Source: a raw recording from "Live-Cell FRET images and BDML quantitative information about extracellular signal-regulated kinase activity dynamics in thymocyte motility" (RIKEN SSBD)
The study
Two-photon imaging of mouse T-lineage cells carrying a nuclear ERK FRET biosensor (Lck-EKAREV-NLS), in a lymph node, thymic lobe and thymic slices, to study ERK activity and thymocyte motility.

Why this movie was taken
One of several overlay recordings comparing sorted thymocyte subsets with and without a MEK inhibitor; inhibitor and control movies are from different dates. CD4 single-positive cells were pretreated with U0126 (10 µM, 15 min), seeded onto a living slice of unlabelled C57BL/6 thymus and imaged within 5 h. Region: medulla according to the paper, cortex in the archive title. Green: CFP + FRET channels; magenta: red-channel autofluorescence; blue: probably collagen second harmonic (channel identities inferred). Labelled cells are few, possibly dim, smooth green discs about 5-7 µm across. Most signal is inferred host autofluorescence: white or magenta bodies (dendritic cells according to the paper) and green specks or clusters. Colour and brightness do not report ERK activity. Excitation 840 nm; maximum projection of 10 planes 3 µm apart, so cells can enter or leave in depth. Field 145 µm, 0.227 µm per pixel; 40 frames, about 32.8 s apart, 0 to 21.3 min. Fixed contrast, brightest bodies clipped; tissue and focus drift uncorrected.

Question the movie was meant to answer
How, if at all, do CD4 single-positive thymocytes pretreated with a MEK inhibitor move within the thymic slice?

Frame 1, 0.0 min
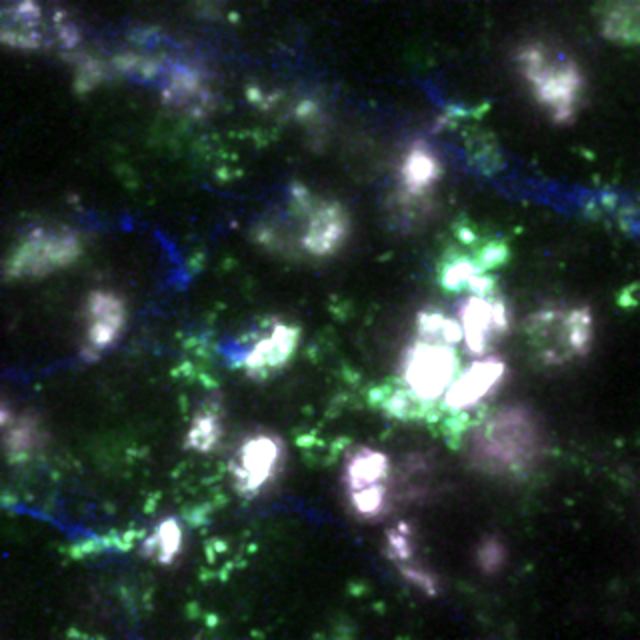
A slice of living thymus is hosting CD4 single-positive thymocytes, cells that have passed positive selection and would normally patrol the medulla, crawling between stromal and dendritic cells and sampling self-peptide on MHC class II before export. In other work, CCR7 ligands draw such cells to the medulla, and TCR contact with self-antigen can slow them; TCR signalling also activates ERK through Ras, Raf and MEK. U0126 blocks MEK, so the experiment asks how these cells move when ERK activation is suppressed. The nuclear biosensor serves here only to mark the seeded cells, and without the control movie no drug effect can be assigned.

At the start, the host tissue dominates. Large granular bodies, some clustered tightly together, are probably dendritic cells or macrophages whose lysosomes hold autofluorescent material, perhaps from digested thymocytes. Fine autofluorescent granules lie between them, probably in stromal or phagocyte processes, and thin strands of probable collagen may follow vessels or septa. The dark spaces are presumably packed with unlabelled host thymocytes. No seeded cell is unmistakable: a few faint, smooth patches on the left side could be nuclei at the edge of the imaged depth, but only independent movement against the granular host cells would support that.

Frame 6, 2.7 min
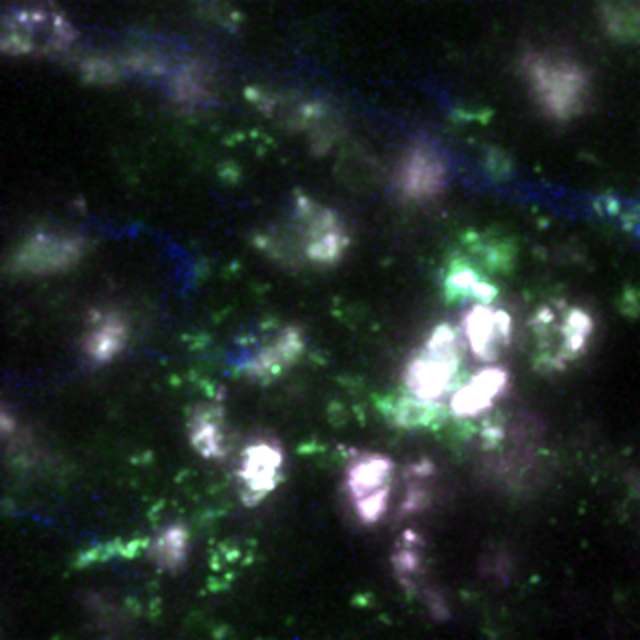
The host phagocytes stay anchored in the slice: over 2.7 min the clustered cells and their scattered neighbours keep nearly the same arrangement, shifting together by only 1-2 µm, which is tissue drift rather than crawling. Several cells in the upper tissue blur and dim while granular detail emerges beside the lower paired body and in the cell right of the cluster. This opposite, gradual change fits a slow shift in the imaged depth better than cells losing or making autofluorescent material.

In that cell right of the cluster, bright granules ring a darker centre, as expected if lysosomes crowd the cytoplasm around a nucleus or large vacuole, which supports the phagocyte reading.

One seeded CD4 thymocyte is probably in view only briefly. A very faint, smooth disc sits in the dark tissue on the large-phagocyte side of the upper collagen strand from the start, is clearest at 1.1 min and fades after 1.6 min. It makes steps of 2-4 µm, toward the strand and back, and stays within about 5 µm of its start, as a cell scanning locally or pausing would. It is too dim and too brief to give a speed. The faint smooth patches on the left fade in place and gain no support as thymocytes. In other work, CD4 single-positive cells in the medulla of thymic slices averaged about 11 µm/min (PMC5352200).

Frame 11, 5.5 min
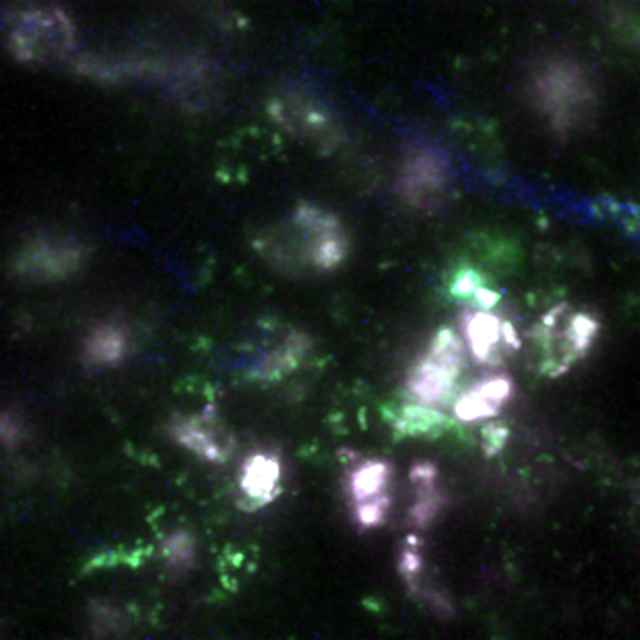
The host phagocytes are still holding their places in the slice, sharing about 1-2 µm of drift, while the imaged depth keeps moving through them. The largest clustered cell fades enough to resolve granules inside it, and the cell right of the cluster sharpens into a mesh of granules around dark compartments. In the upper tissue, fine granules now outline a dark space roughly 14 µm across, perhaps a large cell body, or processes wrapped around unlabelled thymocytes.

One host cell may be remodelling: beside the bright cell at lower left, a compact upright body gradually becomes a slanted, wider one, reaching several micrometres away from its neighbour. A phagocyte extending a process would do this at such a pace, but so would a newly sectioned part of the same cell.

No seeded CD4 cell can be tracked. The smooth patch above the cluster dims without travelling and looks larger than a thymocyte nucleus, so motility under MEK inhibition remains unmeasured here.

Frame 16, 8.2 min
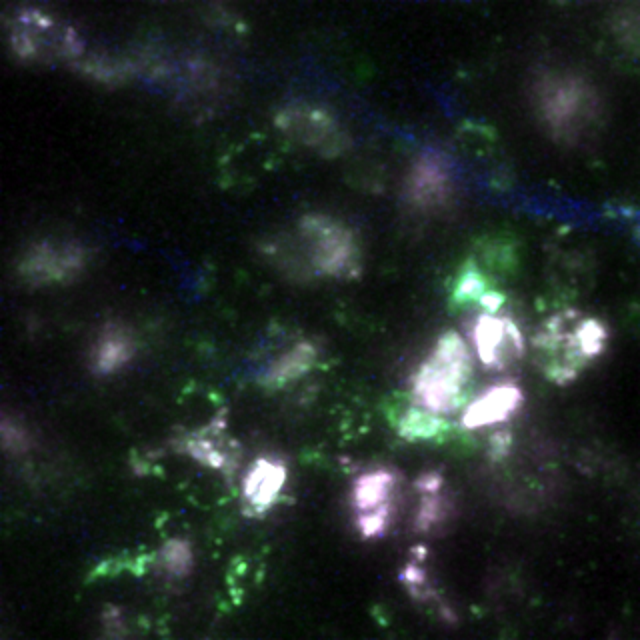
A host phagocyte may be reshaping while its neighbours stay anchored. Beside the bright cell at lower left, the slanted body flagged earlier becomes branched: by about 7.1 min it shows one arm pointing upward and a longer one reaching away from the bright cell, toward granules already lying there, and by 8.2 min the longer arm looks broken. A dendritic cell probing its surroundings could do this. However, the arms emerge while the shared tissue drift, about 2 µm in one direction, is speeding up, and the neighbouring bright cell gains a fine spike at its rim in the same frames. A new section through arms that already existed is therefore just as likely.

Within the cluster, a curved rim now flanks one cell's bright core across a darker gap, perhaps cytoplasm around a vacuole or engulfed material.

The smooth patch above the cluster stays put, further weakening it as a thymocyte. A very faint, smooth disc about 5 µm wide, near the collagen strand in the upper tissue, has the right size for a seeded CD4 cell. It is distinct only at 8.2 min, so it could have entered in depth and gives no speed yet.

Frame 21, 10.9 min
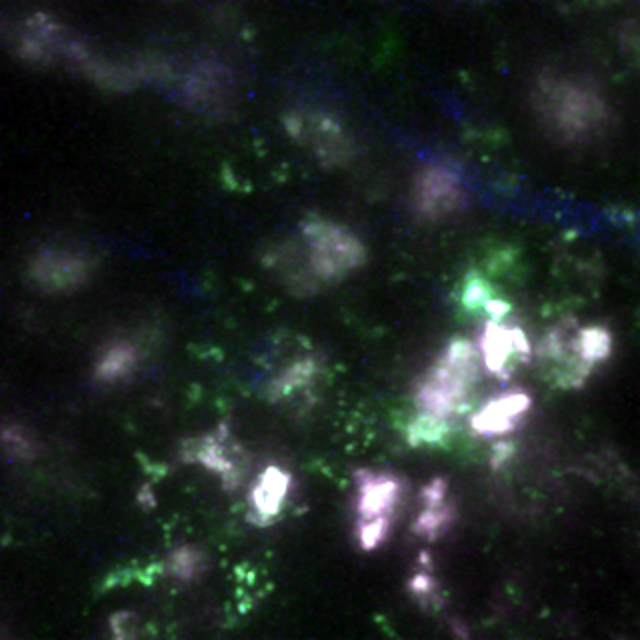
A seeded CD4 thymocyte is probably crawling through the slice, giving the clearest evidence so far of motility after MEK inhibitor pretreatment. The faint smooth disc in the upper tissue first moves about 7 and then 5 µm alongside the collagen strand, staying within about 4-9 µm of it. It slows to 2-4 µm per frame around 9.8-10.4 min, then doubles back, ending with a step of about 8 µm that takes it obliquely away from the strand. Anchored phagocytes share only about 2 µm of drift, so the tissue is not carrying it. If this is one cell, it covers about 26 µm in 2.7 min but ends only about 8 µm from its start. Such a turn fits local scanning; its cause is not visible. Its dimness and large steps still allow confusion between two cells, and a single track shows no drug effect.

A second, much fainter smooth patch beside the strand shifts by several micrometres between 8.7 and 10.4 min while the first disc is also in view. It could be another thymocyte but is barely above the background.

The host phagocyte beside the bright cell at lower left keeps its upward arm, while the longer arm remains interrupted. The granular outline in the upper tissue shrinks to a partial arc, consistent with continuing depth drift.

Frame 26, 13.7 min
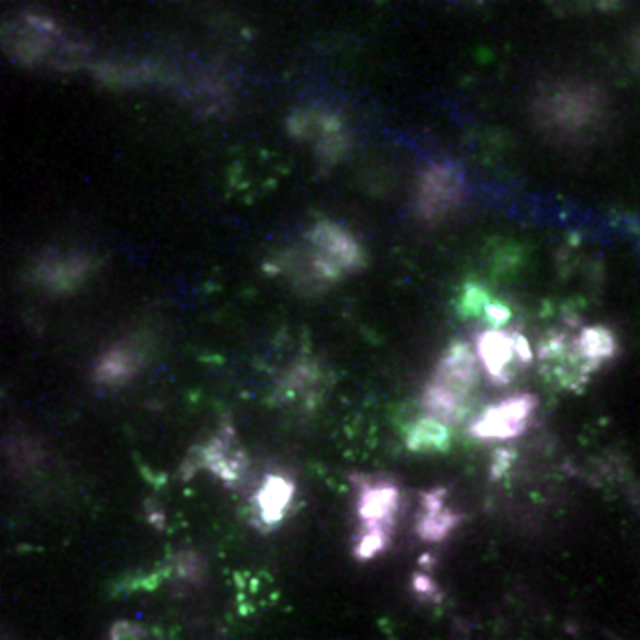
The seeded CD4 thymocyte is now migrating persistently, so MEK inhibitor pretreatment has not abolished motility in this cell. The smooth disc travels on a shallow arc that leaves the collagen strand, going from about 15 to 28 µm away from it, and only at the end bends slightly back toward the strand. It covers about 26 µm and gains about 22 µm net in 2.7 min, while the anchored host cells share only about 1 µm of drift. This averages nearly 10 µm/min, though steps alternate: slow leaving its turn, about 7 µm per frame at 11.5-12.6 min, slow again, then another fast step. Such bouts fit actomyosin-driven crawling between packed cells, and the widening distance argues against the strand guiding this run. The continuous path strengthens the single-cell identification, but one track cannot show a drug effect.

The host granules in the upper tissue close into a ring and then fill its centre by 13.7 min, as expected if the depth drifts onto a granule-studded cell surface. Lower in the cluster, one body resolves a dark centre inside a rim, possibly a vacuole.

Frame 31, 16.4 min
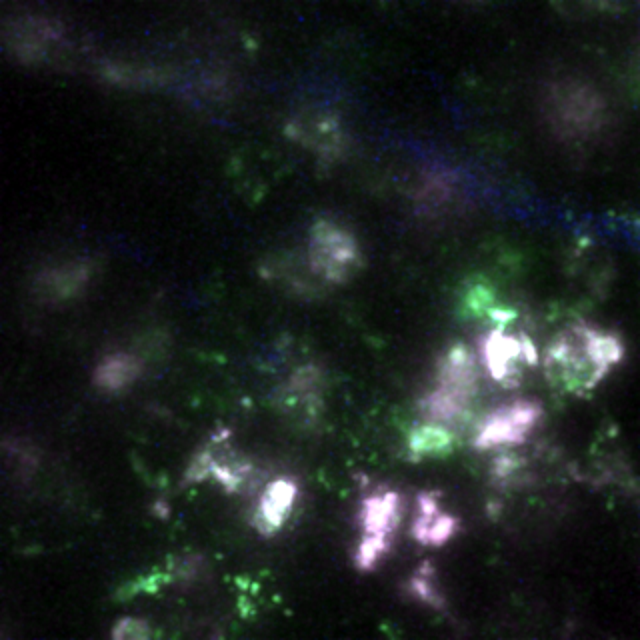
The tracked CD4 thymocyte probably crawls out of the imaged depth, which ends its track. It keeps moving as it goes: between 13.7 and 14.2 min it advances about 3 µm while dimming and blurring, by 14.7 min it has gone a further 5 µm or so, obliquely away from the collagen strand, and by 15.3 min it is gone and does not reappear along its path. A cell moving at nearly 10 µm/min could cross the edge of a 30 µm stack within a frame or two, and depth drift would help. The loss of focus with continued travel fits departure in depth better than arrest. A faint smooth patch at the tissue edge beyond the large phagocyte at 16.4 min cannot be linked to it.

The host phagocytes stay anchored, sharing about 1 µm of drift. The cell right of the cluster resolves into a granule-studded shell around a darker interior, while the upper-tissue granules fade, as expected from continuing depth drift. The branched cell at lower left keeps its upward arm, and its body sharpens into thin struts, so new process movement cannot be separated from refocusing.

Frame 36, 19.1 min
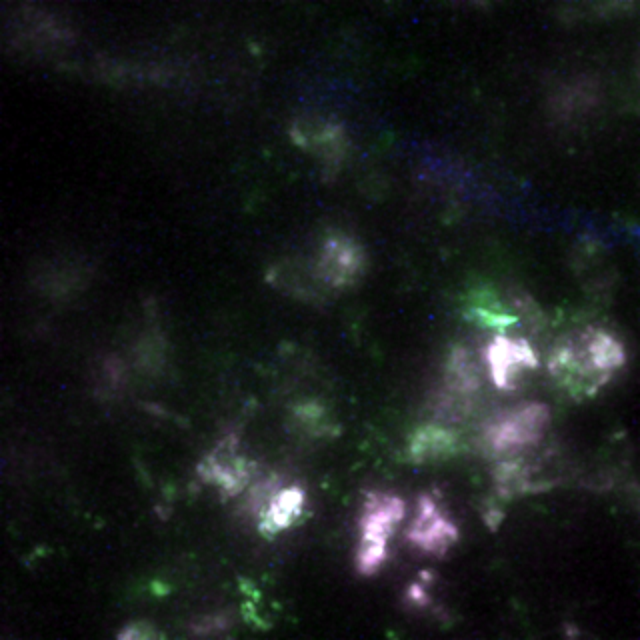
A second motile thymocyte may have come into view, although it is too faint to be certain. A dim, smooth disc about 5 µm wide appears on the large-phagocyte side of the collagen strand by about 16.9 min and barely moves until 17.5 min. It then advances toward the strand and the granular host cell beyond, taking steps of about 4, 4 and 6 µm. Over 1.6 min it gains roughly 13 µm, about 8 µm/min, while the host cells share only 1-2 µm of drift. That resembles the earlier CD4 cell's pace, but it could be the same cell re-entering the imaged depth.

The host phagocytes stay in place. In the cluster, one granular rim opens into an arc and then blurs, as neighbouring bodies dim. The bright cell at lower left instead resolves into granules, so continuing depth drift explains these changes better than remodelling. Below the cluster, a thin, curved border sharpens against a dark space, perhaps stroma beside a vessel or packed unlabelled thymocytes.

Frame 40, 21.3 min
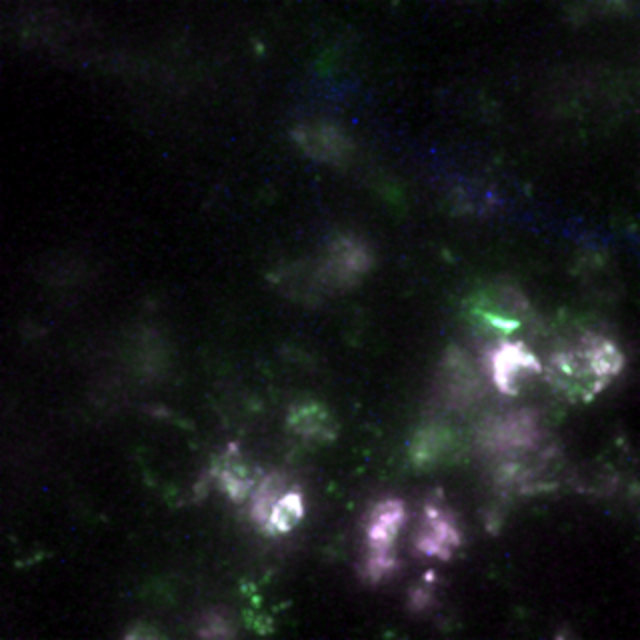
At least two seeded CD4 thymocytes are probably in view, and the clearer one is crawling, so motility after MEK inhibitor pretreatment is not limited to a single cell. By 20.2 min a faint, smooth disc lies on the large-phagocyte side of the collagen strand. It moves about 9 µm and then 4 µm by 21.3 min, roughly 11 µm/min, running alongside the strand at 8-11 µm and passing above the granular host cell. A second disc lies across the strand, on its cluster side, at 19.7 min. It is hard to see at 20.2 min, then sits almost in the same place at 20.8 and 21.3 min, shifting only 2-3 µm, so this cell is slow or pausing. Their simultaneous presence argues against one re-entering cell. The second disc could be the one seen at the strand at 19.1 min, but that would need a jump of about 12 µm in one frame, so the link is insecure.

The host phagocytes stay anchored while depth drift continues. The bright cell at lower left opens into a rim around a dark centre, and the brightest clustered cell becomes a crescent; either gap could be a vacuole, nucleus or engulfed cell.

Overall, the few trackable cells pause, turn and crawl at roughly 8-11 µm/min, but without the control no drug effect can be assigned.

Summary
CD4 single-positive thymocytes crawl through packed thymic tissue, where they can sample antigen on stromal and dendritic cells. MEK-ERK signalling downstream of the TCR may influence this search. Here, autofluorescent host cells, probably phagocytes loaded with lysosomal material, stay anchored for 21.3 min, while slow depth drift gradually changes which of their parts are in focus.

A very faint probable thymocyte shifted a few micrometres back and forth before 1.6 min, but none could be followed further until 8.2 min. One probable CD4 cell then moved about 7 and 5 µm alongside the collagen strand, slowed around 9.8-10.4 min and doubled back by 10.9 min. It next migrated persistently away from the strand, gaining about 22 µm by 13.7 min. It advanced about 8 µm more while blurring, then disappeared by 15.3 min, probably by leaving the imaged depth. A faint second candidate advanced about 13 µm to the strand between 17.5 and 19.1 min. Two discs were present together at the end: one moved about 12 µm from 20.2 to 21.3 min, and the other barely moved. Meanwhile, one branched host cell appeared to reshape, mostly before 8.2 min.

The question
The movie answers this partly. CD4 cells pretreated with MEK inhibitor can still crawl, at roughly 8-11 µm/min, with pauses, a reversal and a persistent run. The best evidence is the track from 8.2 to 14.7 min; 16.9-19.1 and 20.2-21.3 min give weaker support. Host cells drift only 1-2 µm in each 2.7 min interval, always in the same direction and adding up to about 10 µm, so tissue movement cannot explain these paths. Uninhibited CD4 single-positive cells averaged about 11 µm/min in the medulla of other thymic slices (PMC5352200), a similar pace but not a matched control.

The cells are few and dim, identified only by their smooth discs and independent motion, and the tracks are short. Vertical travel is hidden, and stationary seeded cells could be missed, which would bias the sample toward moving cells. Residual MEK inhibition during imaging is not shown. Without the control, the movie cannot say whether the inhibitor changed motility.

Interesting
1. The tracked thymocyte alternates slow and fast steps, and all candidates first appear within about 15 µm of the collagen strand. They do not share one relation to it: one leaves it by about 33 µm, one reaches it, and one runs alongside. Brief contacts could cause the uneven pace, and the dark tissue there makes dim cells easier to see. Confidence is moderate for the uneven pace and low for any guidance by the strand. Faster 3D imaging with labelled dendritic cells, vessels and thymocytes, plus CCR7 or MHC class II blockade, would test it.

2. The host cell at lower left changes from a compact to a branched shape between about 2.7 and 8.2 min and keeps its upward arm. It may be probing its surroundings, but its arms appear as tissue drift speeds up, so depth drift could expose existing arms. Confidence is low. A membrane reporter in CD11c-positive cells, with drift-corrected stacks, would separate these.

3. Several host cells show granules or rims around dark interiors, clearest right of the cluster at 5.5 and 16.4 min. These could be nuclei, vacuoles or engulfed thymocytes. Confidence is high for the pattern and low for engulfment. Nuclear and lysosomal dyes, phagocyte markers and labelled apoptotic thymocytes would distinguish them.

